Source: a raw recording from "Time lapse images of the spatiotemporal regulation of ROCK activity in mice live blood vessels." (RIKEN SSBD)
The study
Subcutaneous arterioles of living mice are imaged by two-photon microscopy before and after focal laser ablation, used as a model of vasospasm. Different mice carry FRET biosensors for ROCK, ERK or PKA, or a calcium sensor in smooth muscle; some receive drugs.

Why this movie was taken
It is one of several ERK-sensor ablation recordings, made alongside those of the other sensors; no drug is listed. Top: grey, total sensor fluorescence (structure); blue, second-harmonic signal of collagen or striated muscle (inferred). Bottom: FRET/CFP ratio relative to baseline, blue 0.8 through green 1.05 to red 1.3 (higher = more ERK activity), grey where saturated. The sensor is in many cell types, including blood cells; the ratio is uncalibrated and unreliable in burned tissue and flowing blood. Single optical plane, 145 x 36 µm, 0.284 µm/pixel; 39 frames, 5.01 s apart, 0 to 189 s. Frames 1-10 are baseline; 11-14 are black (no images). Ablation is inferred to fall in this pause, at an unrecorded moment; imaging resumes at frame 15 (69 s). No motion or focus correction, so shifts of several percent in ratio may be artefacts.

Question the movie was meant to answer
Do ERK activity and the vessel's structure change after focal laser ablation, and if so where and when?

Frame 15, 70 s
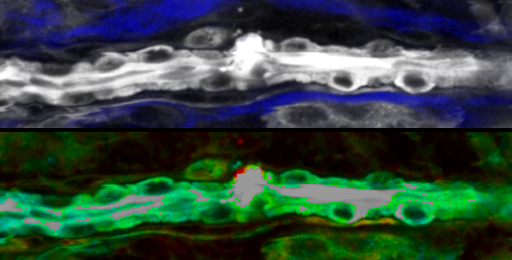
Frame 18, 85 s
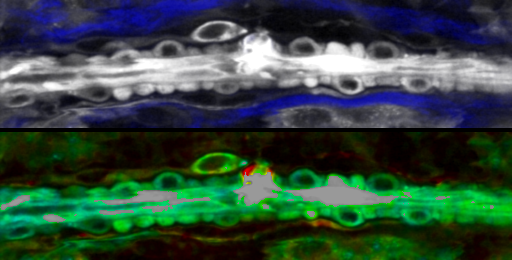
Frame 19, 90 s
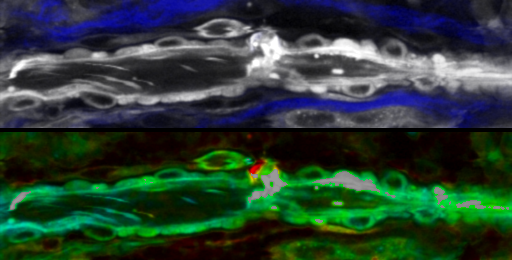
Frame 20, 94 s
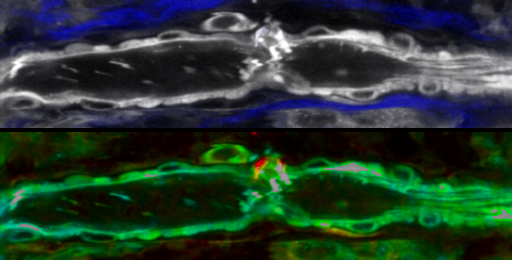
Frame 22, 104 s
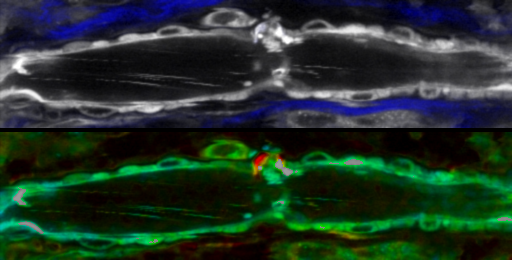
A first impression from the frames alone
A mirror lesion on the unburned wall, possibly left by contact while the vessel was clamped. Seen: the burned wall and opposite wall are pressed together at 70 to 85 s. As the lumen opens at 90 to 99 s, bright material spans it at the burn, then parts by 104 s and leaves a remnant on the opposite wall. That remnant becomes an upright pillar by 119 to 129 s and stays to the end, bending but rooted in the same place. Inference: closure may have glued the two walls together, and reopening may have torn the bridge, transferring burned material or stripping endothelium so that platelets could adhere. A spasm would thus turn a one-sided wound into a two-sided thrombus and stenosis. Direct laser damage to the opposite wall is the main alternative.

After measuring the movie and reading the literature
Clot stump left on wall opposite a burn
In one of four movies, a small artery that clamped shut after a laser burn reopened, a plug across its channel parted, and a stump stayed rooted on the unburned wall for a reason that this movie cannot show.

Missing tests first. The cause of the stump needs a z-stack, labels for platelets and endothelium, and vessels burned without constriction. None can be run here. The available repeat test went against generality: 0 of 2 informative movies show a stump, and a third never reopens.

What is seen is one event in 1 of 4 movies. The arteriole is shut when imaging resumes. As it reopens, bright material spans the channel at the burn in frames 19-21 and has parted by frame 22. One end stays with the burn and becomes the large clot. The other stays on the unburned wall as a stump 6-7 um tall in frames 24-30, rooted within a few micrometres of one place to the end and much brighter than the lumen elsewhere. Nothing protrudes there before the burn.

The wall under the stump stands 3.0-3.4 um proud of its flanks in frames 20-23, while 22 other positions reach at most 1.0 um. This is real but ambiguous. Referred to surrounding tissue, the wall moves inward by less than 1 um and mostly lags as its neighbours dilate. It then catches up gradually, without a step when the bridge parts. A tether, or a stiff injured segment, would each do this.

My draft favoured injury before reopening. Its control did not support that. In frames 15-18 the muscle layer opposite the burn has 0.59 of its baseline brightness, but other places have 0.66 to 0.74. It stands out in frames 20-25 (0.42, next lowest 0.75), then again not in frames 32-39 (0.44 against 0.47). A nodule at the root is present while the vessel is shut, but contact had already begun, so it does not separate contact from direct injury. Fading of the opposite cell in _023 was not selective either.

Could processing produce it? Smoothing and gamma change contrast, and parts of the bridge are saturated, but they cannot create a structure persisting for about 18 frames. Reference-tissue drift is at most about 5.5 pixels. The single plane is the serious limit: a ring-shaped clot could look like two separate pieces.

I conclude that the stump is probably the far end of a parted plug (about 70%), of unproven composition, and that its anchoring is unexplained. The nearest paper that I opened shows endothelial loss and platelet adhesion after brief carotid ligation (PMC7653917). What remains new is one live view of a plug parting as a spasm relaxes. I did not find the source paper.

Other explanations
1) Contact welded the walls and tearing stripped the lining (finder's idea), about 25%. For: nodule, proud wall, fan-shaped membrane in frames 20-21. Against: no abrupt recoil at parting; no stump in _017. 2) Opposite wall injured by the ablation itself (heat, a shot during constriction, or burned muscle cells that wrap round the vessel), about 35%. For: dim muscle segment at the burn position in frames 20-25 (0.42 vs at least 0.75 elsewhere). Against: dimming before reopening is not distinct from other places (0.59 vs 0.66-0.70), so it is not shown to precede tearing; in _023 the cell opposite the burn does not fade selectively: median 136 to 101 (frame 24) to 122 (frame 38), while another cell falls 150 to 104. 3) Slice through one ring- or curtain-shaped clot joined to the burn out of plane, about 30%. For: faint filaments in the gap. Against: fixed root nodule and proud wall. 4) Other, including focus or drift artefact, about 10%; drift up to about 5.5 px cannot make the stump.

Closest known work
PMC7653917 (passages opened), nearest: temporary ligation of mouse carotid, twice 60 s, causes local endothelial denudation and sub-occlusive platelet thrombi within 5 min. Same: brief closure, then platelet adhesion at the closed place. Differs: external ligature, large artery, no burn, no bridge seen parting. Left as new: one live view of a plug parting as a spasm relaxes. PMC8445961 (passages opened): platelet pedestals and columns at vein puncture wounds. Same: discrete columns rooted on a wall. Differs: rooted at the wound, fixed tissue, no opposite wall. PMC7383902 (passages opened): biosensor imaging review with thrombosis; the passages read mention no opposite-wall lesion. PMC4037567 (not opened, abstract opening only): microcirculation and microthrombosis in vasospasm after haemorrhage.

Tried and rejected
Withdrawn from my first draft after a check: that muscle dimming before reopening shows earlier injury (other windows 0.66-0.74 against 0.59; the left flank was itself 65-101 in frames 15-18); that the wall is clearly drawn inward; and that the _023 opposite cell fades (a check rim values 162, 88, 129, 35, 30, 96-80 were erratic and had no neighbour control). Drift as the cause. Burned material as the bulk of the stump. Edge value at frame 30 (0.14 um) is a tracking failure; frames 35-36 fall to 1.3-1.4 um and are kept as counter-readings. First script failed on an import.

